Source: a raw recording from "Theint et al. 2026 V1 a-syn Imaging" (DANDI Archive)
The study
Lewy body dementias involve alpha-synuclein aggregates in cortical neurons and impaired visual perception. Thy1-jRGECO1a mice were injected in primary visual cortex (V1) with alpha-synuclein pre-formed fibrils, which seed aggregates, or a control solution, then imaged awake through a cranial window over the following months.

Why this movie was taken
It is one of many recordings of spontaneous or grating-evoked activity, collected to compare mice over time. Here mouse 307, awake and head-fixed, faces a black screen 3 months after injection; the file does not say which injection it got. The field is upper-layer V1. Left: jRGECO1a fluorescence, brighter when neurons and their processes fire; it does not report aggregates. Right: dF/F in the same field against each pixel's 30th percentile in this clip, black 0% to white +65%; faint flickering grain is photon noise. Pixels are 1.1 µm. The clip is 59.6 s, 150 frames 0.4 s apart, each averaging 4 raw frames (10 Hz), cut from raw frames 1148-1747 of 3000. Frames were rigidly aligned in-plane and smoothed; motion in depth remains and bleaching was not corrected. The picture may be rotated or mirrored.

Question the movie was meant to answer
Without a patterned visual stimulus, which cells or processes in this field change in brightness, when, and how often?

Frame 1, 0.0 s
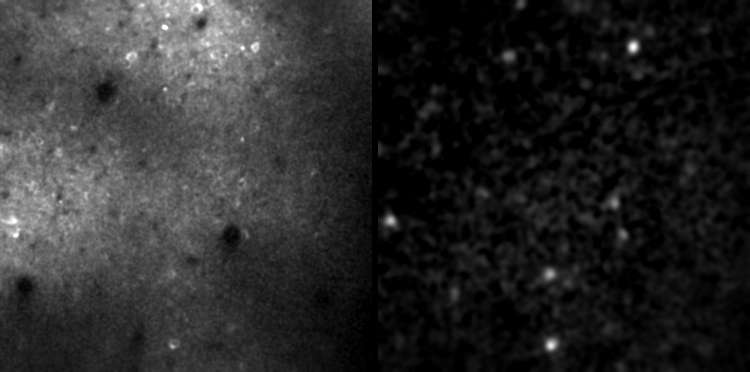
This is a small patch of upper-layer visual cortex in an awake mouse. Its neurons are set in a felt of dendrites and axons (neuropil) and fed by vessels, which carry no indicator and probably account for the large dark round gaps. When a neuron fires, voltage-gated channels admit calcium, which binds jRGECO1a and brightens it; pumps then clear the calcium, so the signal outlasts the spikes. Several somata appear as rings because the indicator is largely kept out of the nucleus. Facing a black screen, these cells are driven by ongoing recurrent and long-range input and by behavioural state rather than by patterned vision. The recording asks how often they fire and whether they fire together; neither the injection nor any aggregates can be read from it.

Activity is sparse at this moment. About half a dozen compact sites stand above their own baselines, and the strongest coincide with ring-shaped or bright cell bodies, so they are probably somatic calcium transients, some perhaps already decaying. One lies beside a presumed vessel. The neuropil shows only faint grain, with no field-wide wave. Several small bright puncta show no matching rise, so steady brightness here does not mean firing. Movement in depth could mimic a single-frame rise, so the time course must decide.

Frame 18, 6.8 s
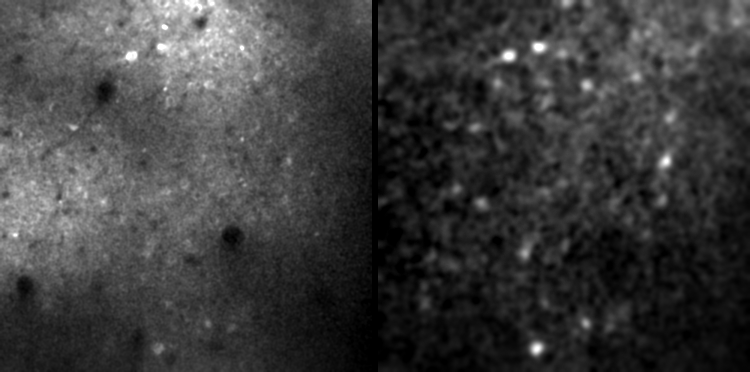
The network stays mostly quiet for several seconds, then many sites brighten together. The sites raised at the start decline stepwise and are near baseline by 1.2 s, as calcium clearance predicts: in other Thy1-jRGECO1a mice the signal halves in 0.11 to 0.18 s (PMC6181368).

Scattered single cells then rise for a sample or two, some by 40 to 70%, such as a lower-edge soma at 3.2 and 3.6 s. Neuropil is near its floor at 2.8, 4.0 and again from 5.6 to 6.0 s. It jumps at 6.4 s, when the lower-edge soma and two upper sites lead. By 6.8 s it is raised most toward the upper edge, and the cell faintly raised at the start has joined the soma next to it at the top of the scale.

A shared burst of input could explain this. Arousal or movement may contribute, although in darkness running barely drives excitatory V1 cells (PMC5030095). A thin dark line beside the upper vessel, probably a capillary, deepens slightly with the burst, so a small focal shift is possible. The steady puncta keep most of their contrast, however, so the shared rise is probably mainly calcium.

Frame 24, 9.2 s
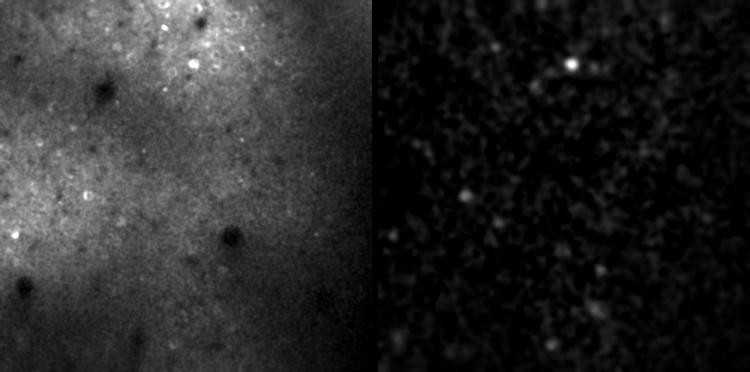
The shared burst reaches its highest neuropil signal at 7.6 s, then wanes over the next 1.6 s as each cell follows its own course. Of the two neighbouring somata near the upper edge, one holds its peak from 6.8 to 7.6 s, is a little weaker at 8.0 s, halves by 8.4 s and is nearly at baseline by 9.2 s. Its ring is still faintly visible at 8.4 s, so calcium decay fits better than loss of focus; the slow fall probably means that spiking tapered off. Its neighbour peaks at 6.8 s, fades to a moderate signal by 7.6 s and is near baseline by 9.2 s. The lower-edge cell loses half its signal between 7.2 and 7.6 s.

New cells join as the burst wanes. An upper-left soma becomes strong at 8.0 s and fades from 8.4 s. A different upper cell then appears at 8.8 s and is strongest at 9.2 s, and a ring-shaped soma farther down rises in both frames.

The dark line beside the vessel has also gone by 9.2 s, so focus may have shifted slightly, but the gradual neuropil decline favours waning shared input.

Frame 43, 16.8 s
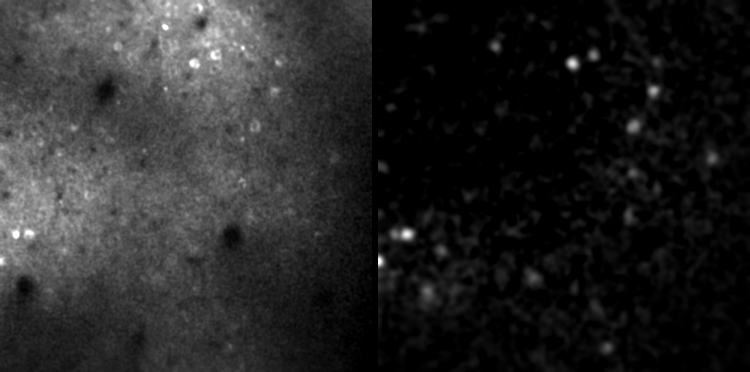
Activity passes among different neurons rather than recurring as one shared burst, and a few cells fire more than once. The upper cell that peaked at 9.2 s is still strong at 9.6 s, returns weakly at 10.8 s and peaks again at 16.4 s. A second upper soma is raised from 10.8 to 11.6 s and again from 14.8 to 15.6 s; its neighbour is raised at both 15.6 and 16.8 s. Lower down, one cell peaks at 12.4 and again at 15.2 s, another peaks at 14.8 s, and a nearby but separate pair is bright at 16.8 s. Changing combinations of recurrent and long-range input probably recruit these cells, each through a brief run of spikes.

Neuropil rises modestly at 11.6 s, builds again from 14.8 to 15.6 s and is low by 16.8 s. At 14.4 s it is darkest toward the upper right, and at 16.8 s toward the upper left, while several ring-shaped somata emerge on the right. Regional activity explains this readily. A slight tilt of the tissue remains possible, so those new rings are less certain transients than the repeating cells.

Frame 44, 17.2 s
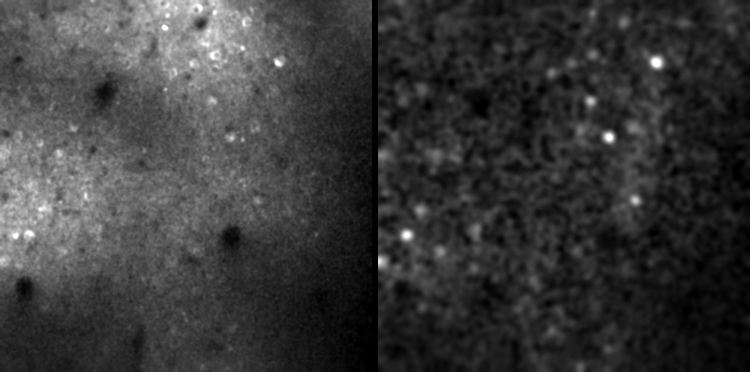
Activity passes to another set of neurons within 0.4 s as shared input returns. Neuropil rises across the whole patch, from about 2% to 9% on average, including the upper left that was darkest. Over the same interval the strongest upper soma at 16.8 s falls to about half its signal, and the ring-shaped cells on the right weaken with it. jRGECO1a in Thy1 mice can halve in under 0.2 s (PMC6181368), so losses of this size are what calcium clearance predicts once a cell stops spiking.

Of the newly bright sites, the upper-right soma was already a faint ring at 16.8 s and is now at the top of the scale. A soma midway down goes from baseline to the top of the scale, and two others rise to about +50%. The steady puncta lose a little contrast, so a small focal shift is possible, but rises this large are better explained by spiking. In the lower-left pair, one cell stays strong while its neighbour falls, fitting separate spiking histories.

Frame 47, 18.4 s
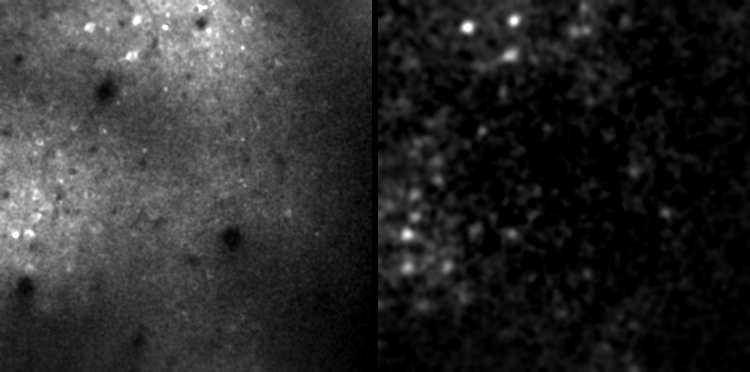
Activity moves from the middle and right of this patch to neurons near the upper edge and lower left. The soma midway down is strongest at 17.6 s, falls by a third at 18.0 s and is nearly at baseline by 18.4 s. The upper-right cell has already lost almost half its signal by 17.6 s, when a lower-right cell peaks. Such separate courses, each fading over one to three samples, favour real calcium transients followed by clearance.

Near the upper edge, one soma rises at 18.0 s and strengthens at 18.4 s as another joins it. A third site, the ring near the upper vessel, is elongated in both samples by a short process at its side, perhaps a proximal dendrite. The lower-left cell dips at 17.6 s and then recovers, possibly a second run of spikes.

By 18.4 s neuropil is dark through the centre and right but still raised along the left side and upper edge. Regional activity could explain this split. Steady puncta in the lower half are also dimmer than at 18.0 s while those at upper left hold, so a modest tilt in depth probably adds to it.

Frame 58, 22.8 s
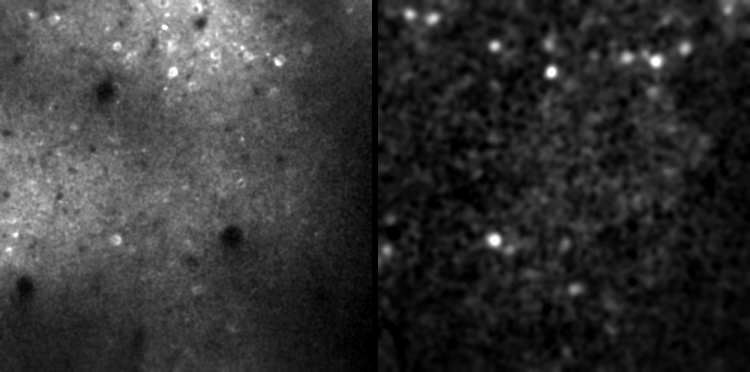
Firing passes between single neurons, then many become active together at 22.8 s. The upper-edge somata of 18.4 s fade over the next two samples as another upper soma becomes bright. It holds from 19.2 to 20.0 s and weakens stepwise through 21.2 s, fitting a run of spikes followed by calcium clearance. An upper-right soma peaks at 19.6 s, rises again at 20.4 s and is strong once more at 22.8 s, three separate bouts. A cell just below it starts at 19.6 s, more than doubles its brightness at 20.0 s and is still clear at 20.4 s, so its transient is secure. Neuropil is raised moderately from 19.6 to 20.8 s alongside these cells.

The patch is nearly silent at 21.6 s. An upper-left soma and a lower ring are active again by 22.0 s, and the ring peaks at 22.4 s. By 22.8 s several more upper somata are bright and neuropil is raised broadly. Single cells therefore lead the shared rise, as recurrent recruitment or a growing common input could produce.

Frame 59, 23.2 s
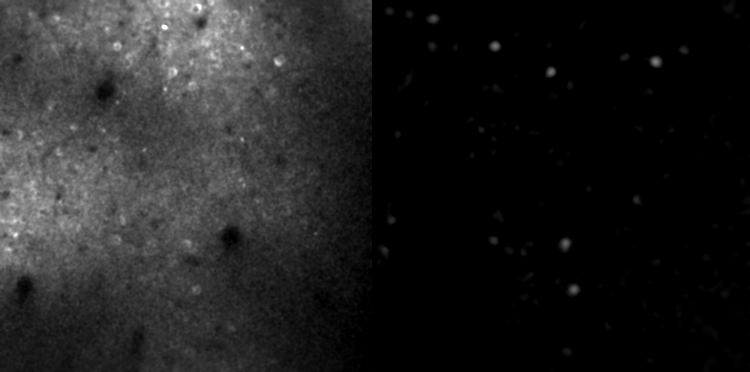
The burst of shared activity collapses within 0.4 s, leaving a few neurons above baseline. Neuropil, broadly raised at 22.8 s, now sits at or below its baseline almost everywhere; total fluorescence falls by about 14%. The steady puncta and vessel outlines look the same in both frames, so the tissue has hardly moved in depth. Loss of shared input followed by calcium clearance is the better reading, since jRGECO1a in Thy1 mice halves in 0.11 to 0.18 s (PMC6181368) and most of a signal can be gone in 0.4 s.

Four upper somata remain clearly raised though weaker, fitting calcium still being cleared after larger spike runs. Their neighbours are nearly at baseline, so they probably fired less or stopped sooner. The strong lower ring loses most of its signal, and its outline fades too, as a dim resting cell would.

Against this general dimming, a cell to the right of that ring keeps a moderate signal with its ring now distinct, and another below is weaker but still raised. Both probably spiked more recently than their surroundings.

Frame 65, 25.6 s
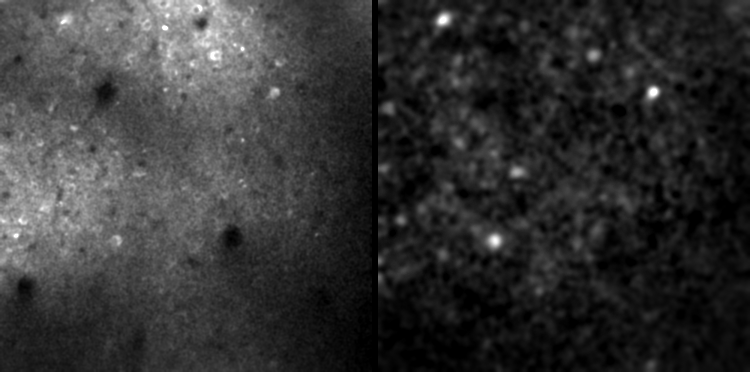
Firing is handed from one soma to another after the 23.2 s collapse, then several cells become active together. By 23.6 s the four upper somata have almost faded, but another upper soma is faintly rising. It is strong at 24.0 and 24.4 s and near baseline by 24.8 s, when a separate ring close by brightens. Bright puncta around them stay in place, so these are two cells, and the first one's quick loss is within reach of calcium clearance. The second peaks at 25.2 s and is weaker at 25.6 s with its ring still visible, as clearance predicts. A left-edge site stays raised from 24.4 to 25.2 s, then weakens.

At 25.6 s an upper-left soma and a lower-left one become strong from little signal, while an upper-right soma continues a rise begun at 25.2 s. Neuropil rises widely, less along the lower edge. Shared input probably contributes, but the staggered onsets suggest each cell also has its own drive.

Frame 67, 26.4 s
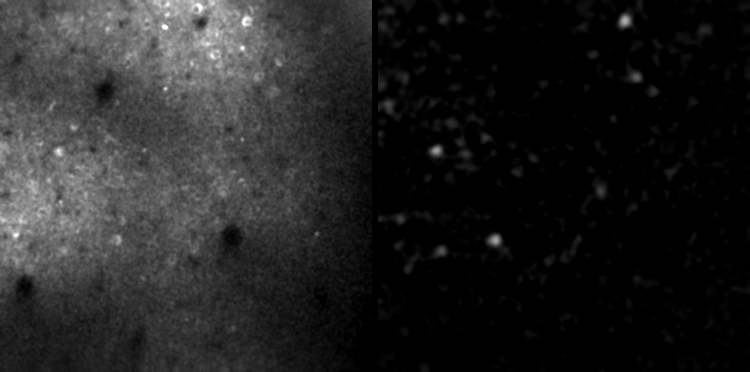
The burst of shared activity peaks at 26.0 s and ends by 26.4 s, but its neurons drop out one by one. By 26.0 s the upper-left and upper-right somata have lost about half the signal they had at 25.6 s, and by 26.4 s nearly all of it, a stepwise fall that fits calcium clearance. The lower-left soma instead stays near the top of the scale at 26.0 s and is weaker but still a visible ring at 26.4 s, fitting a longer spike run. At 26.0 s a left-edge cell and a ring beside the lower vessel also peak, having begun to rise at 25.6 s, then almost fade by 26.4 s.

Neuropil is slightly higher at 26.0 s than before, then falls to or below baseline nearly everywhere by 26.4 s, much as at 23.2 s. Steady puncta lose no contrast at this step, so waning shared input and fast clearance explain the loss better than movement in depth. Against it, a ring-shaped soma near the upper edge and a compact left-side cell brighten. They are probably newly firing.

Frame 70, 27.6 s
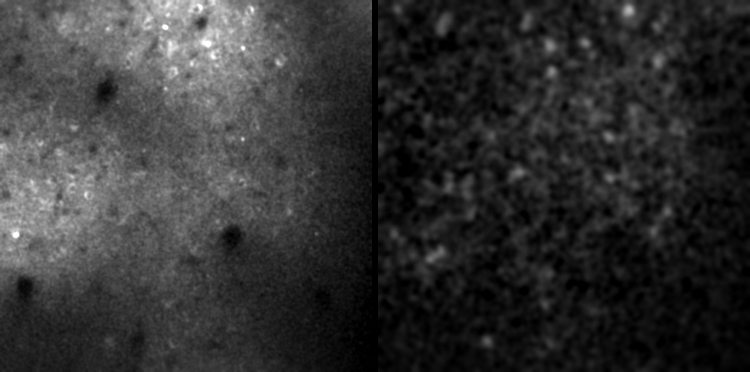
Two neurons keep the calcium signals they gained at 26.4 s, while activity around them first falls further and then returns across the patch. The ring-shaped upper soma and the compact left-side cell weaken at 26.8 s but are strong again at 27.2 s, so they are well supported as active cells, probably firing a second time. The lower-left soma is near baseline by 26.8 s, completing its decline.

By 27.6 s both persistent cells have fallen to about a third of their signals and their outlines are hard to see against the brighter surroundings. jRGECO1a clearance in 0.4 s can account for that. A separate soma beside the upper one, already raised at 27.2 s, remains active.

Neuropil is near its lowest at 26.8 s, rises patchily at 27.2 s and is broadly raised at 27.6 s, most through the centre and upper right. Several upper somata brighten with it, but only moderately. Returning shared input, rather than refocusing, probably builds this rise, since the steady puncta barely change.

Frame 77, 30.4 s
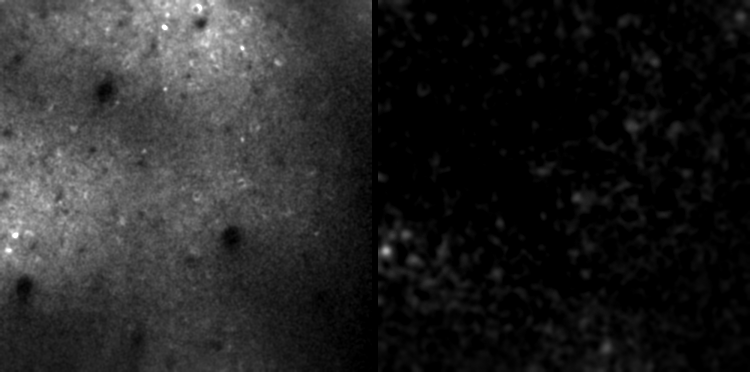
Firing passes through several neurons in turn and groups briefly at 29.2 s, then the patch falls to one of its quietest states so far. A middle soma, faint at 27.6 s, strengthens through 28.0 and 28.4 s and is weak by 28.8 s, a stepwise course that fits spiking followed by calcium clearance. A ring beside the lower vessel is bright at 28.0 s and half as bright at 28.4 s, probably a short spike run. Two upper-right somata peak at 28.8 s: one, already raised at 28.4 s, is gone by 29.6 s, while the other holds the top of the scale to 29.2 s and retains a weak signal to 30.0 s, probably after a larger calcium load.

At 29.2 s a right-side soma and two upper ones are strong together and neuropil is at its highest of this interval. Another central soma, bright at 29.6 s, fades over the next two samples.

Neuropil then sinks to or below baseline across the upper and central patch by 30.0 s, least at lower left. Steady puncta show no matching change, so reduced shared input is the likely cause. A compact left-edge site brightens at 30.4 s, not yet confirmed as firing.

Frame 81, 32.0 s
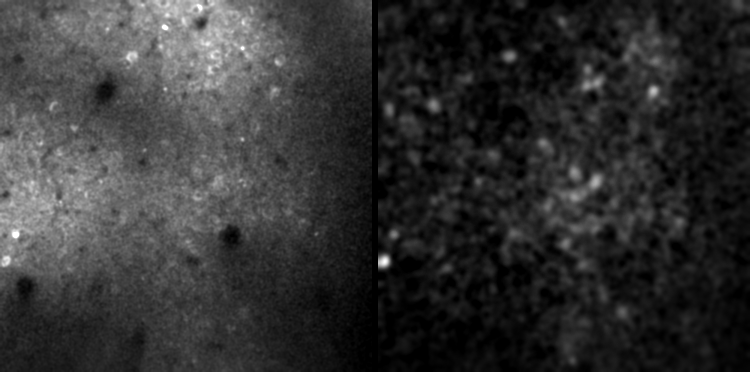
The patch passes from near silence back to shared activity in about 1.2 s, with single neurons leading the neuropil. At 30.8 s almost everything is at or below baseline except a few sites, including a soma right of centre. Its signal is gone by 31.2 s though its faint ring remains, so it probably fired briefly. Two central cells then rise at 31.2 s and persist at 31.6 and 32.0 s, despite changing surroundings, which makes them the best-supported calcium transients here. Nearer the upper edge, a pair appears at 31.6 s; one member drops out by 32.0 s as close neighbours join the other.

By 32.0 s neuropil is raised broadly, most through the centre and upper right, and several upper rings appear. Recruited recurrent input could build this way, and with no accompanying change in the fixed structures around them the new rings are probably active cells. The left-edge site of 30.4 s vanishes by 30.8 s, so it remains unconfirmed; the ring now at the top of the scale lies slightly lower and is probably another cell.

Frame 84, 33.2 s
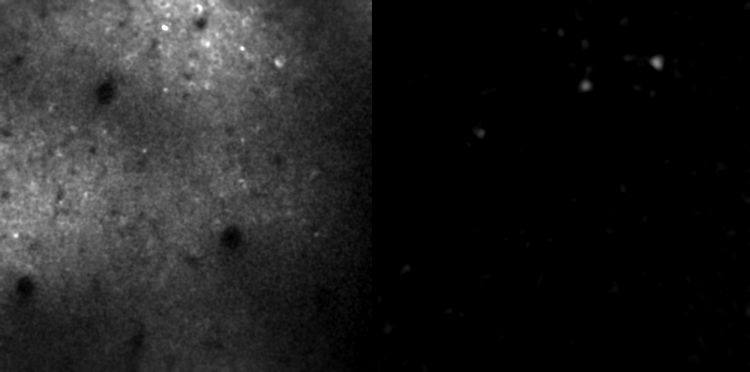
The shared activity of 32.0 s narrows to a group of upper-right neurons, then ends in the most complete loss of signal so far. One soma there brightens to the top of the scale at 32.4 s, is weak by 32.8 s and gone by 33.2 s, a course that fits a spike run followed by calcium clearance. Several neighbours join at 32.4 s and mostly hold through 32.8 s, probably recruited by common local input. A soma nearer the centre peaks later, at 32.8 s. Of the two central cells, one is lost by 32.4 s and the other weakens, then almost disappears.

Neuropil falls below baseline first in the lower part, then nearly everywhere by 33.2 s. The loss takes two samples and the steady puncta keep their contrast throughout, so waning input with fast clearance is a better explanation than movement in depth. The left-edge ring falls from the top of the scale to near baseline by 32.8 s, and its outline goes with it as a quiet cell is barely brighter than neuropil. Two upper somata stay raised, the firmest sign of calcium still elevated after firing; a fainter left-side site is less certain.

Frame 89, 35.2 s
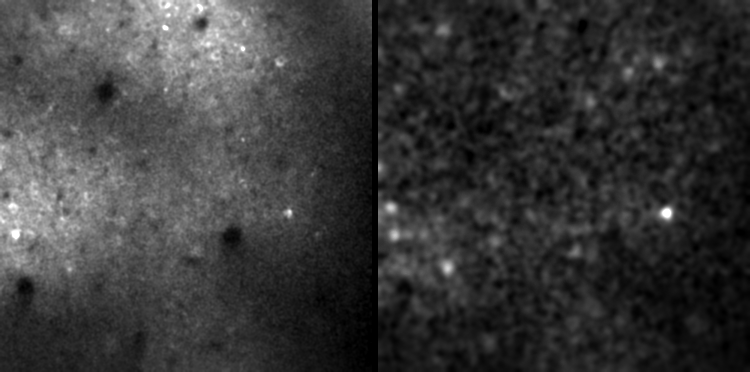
Single neurons resume firing after the near-blank moment at 33.2 s. Low neuropil signal returns within 0.4 s, as renewed shared input could produce. The upper-right soma that stayed raised at 33.2 s brightens again at 33.6 s and then fades stepwise through 34.8 s, probably a second run of spikes followed by calcium clearance; the other upper soma is already gone by 33.6 s.

An upper and an upper-left soma start at 33.6 s, peak at 34.0 s and are weak by 34.4 s, probably after brief spike runs. The clearest repeat is a cell on the right: it starts at 33.6 s, roughly doubles its brightness at 34.0 s, stays strong at 34.4 s, falls to about a quarter of that rise by 34.8 s and is at its brightest at 35.2 s, probably a second spike run. Its neighbour does the reverse, strong at 34.4 s and nearly lost by 35.2 s, as separate drive to each cell would produce.

At 35.2 s a left-edge pair and a lower-left soma brighten as neuropil rises broadly, one of the largest shared rises so far. Shared input probably recruits them together.

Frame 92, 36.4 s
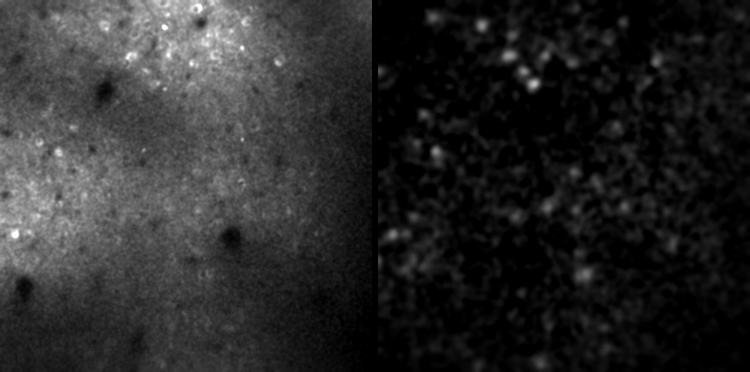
Firing shifts from neurons in the lower half of this patch to a group near the upper edge as shared activity wanes. The right-hand soma holds its second signal through 35.6 s, is at about half by 36.0 s and nearly gone by 36.4 s, fitting a longer spike run followed by calcium clearance. One left-edge site peaks at 35.6 s and fades stepwise, while its partner drops out by 35.6 s. The lower-left soma stays bright at 35.6 s, falls to less than half at 36.0 s and is near baseline at 36.4 s, a course that clearance also explains.

An upper-left soma rises at 35.6 s, peaks at 36.0 s and is weak by 36.4 s, and two upper-right somata flash at 36.0 s. Another upper soma persists through 36.4 s as close neighbours join it, perhaps through common local input.

Neuropil is still raised at 35.6 s, then falls over two samples to about a third of that level. New upper rings emerge meanwhile, so this is a change in which cells are driven as well as a waning of shared input.

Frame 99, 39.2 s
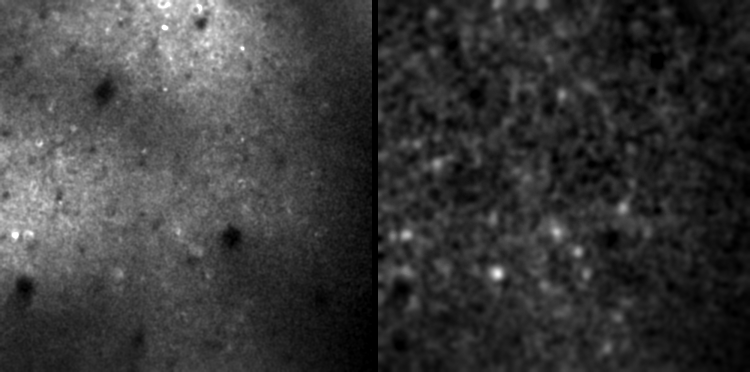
Firing moves from the upper edge to the left side and lower half. At 36.8 s a left-edge site and a lower-left soma brighten as the upper group thins. By 37.2 s the soma's signal is weaker and drawn out into an elongated one, possibly a dendrite.

An upper-right soma builds from 37.2 s to a peak at 37.6 s, is weak at 38.0 s and gone by 38.4 s, a rise and fall that fits a brief spike run. At 39.2 s it stays at its quiet level while neuropil brightens around it, so it looks dark by contrast; it is probably silent while its neighbours are driven.

The firmest transients belong to a lower cell that appears at 37.6 s, peaks at 38.0 s, weakens through 38.8 s and is almost as strong again at 39.2 s, probably a second spike run. A left-edge site raised at 37.6 s also returns then.

Neuropil is raised broadly at 37.6 and 38.0 s, mainly in the lower half at 38.4 s, low at 38.8 s and raised across the patch at 39.2 s. Two shared bursts about a second apart would produce this, with the lower half holding its input longer.

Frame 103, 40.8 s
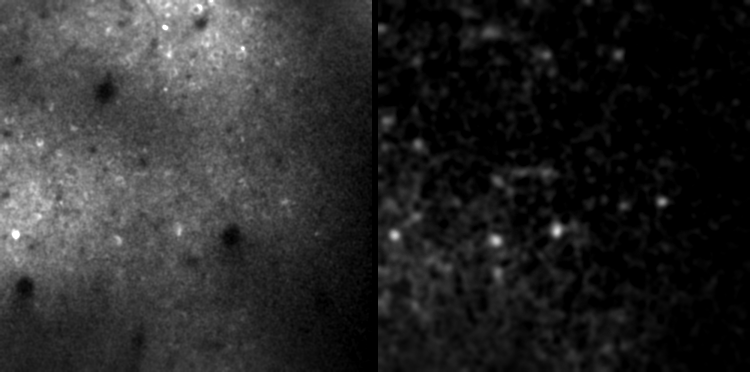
The firmest firing here is in the lower cell, which completes a full rise and fall. Its signal peaks at 39.6 s, is still high at 40.0 s, then fades through 40.4 s to about a third of its peak at 40.8 s, as calcium clearance after a tapering run of spikes would produce. A left-edge cell stays bright from 39.6 to 40.4 s before weakening. A row of sites near the lower edge rises together at 39.6 s, perhaps through common input, but only its rightmost member stays strong at 40.0 s.

A middle-left and an upper soma reach the top of the scale only at 40.4 s and keep a third to a half of that signal at 40.8 s, the size of loss that clearance predicts after brief firing. A central site raised at 39.2 s weakens and returns at 40.8 s, possibly firing again.

By then neuropil has dropped across the upper and right areas but less at lower left, and a thin dark line lies near the upper edge. Here the steady puncta are also dimmer than usual, so waning input and a modest shift in depth probably combine; a faint streak may be a dendrite entering focus.

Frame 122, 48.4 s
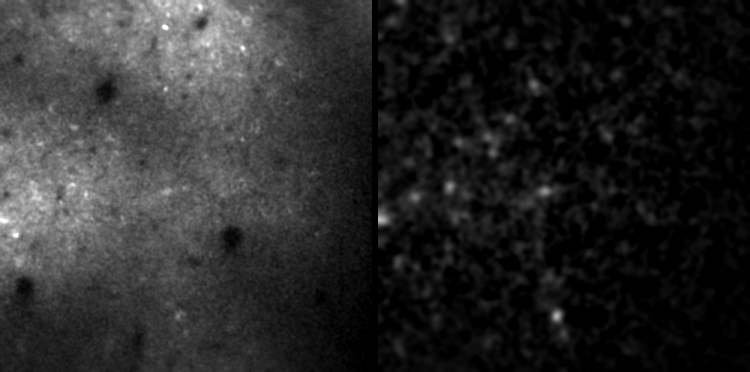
Firing becomes sparser, passing between single neurons and small groups. Two cells bright at 40.8 s, one at the left edge and one farther right, keep weak signals at 42.0 s as neuropil falls almost silent by 42.4 s. The second brightens again at 42.8 s, so it fired a second time. A close neighbour of the left-edge cell is strong at 42.8 and 43.2 s, and a soma cut by the patch border peaks at 42.4, 43.6 and 45.2 s, apparently three bouts.

An upper-right soma reaches the top of the scale at 44.8 s and fades over the next two samples. Several other upper somata brighten together at 45.2 s with the largest neuropil rise of this interval, which is still less than half of the strongest earlier bursts. A left-middle cell is raised from 46.0 to 46.8 s. A separate neighbour peaks at 47.2 s, weakens and rises again at 48.4 s, probably a second spike run.

Neuropil dips by 47.2 s and partly returns at 48.0 s. A lower ring, a left-edge site and a central streak all appear at 48.0 s and persist at 48.4 s; the streak ends in a compact bright spot, probably an active dendrite or small soma.

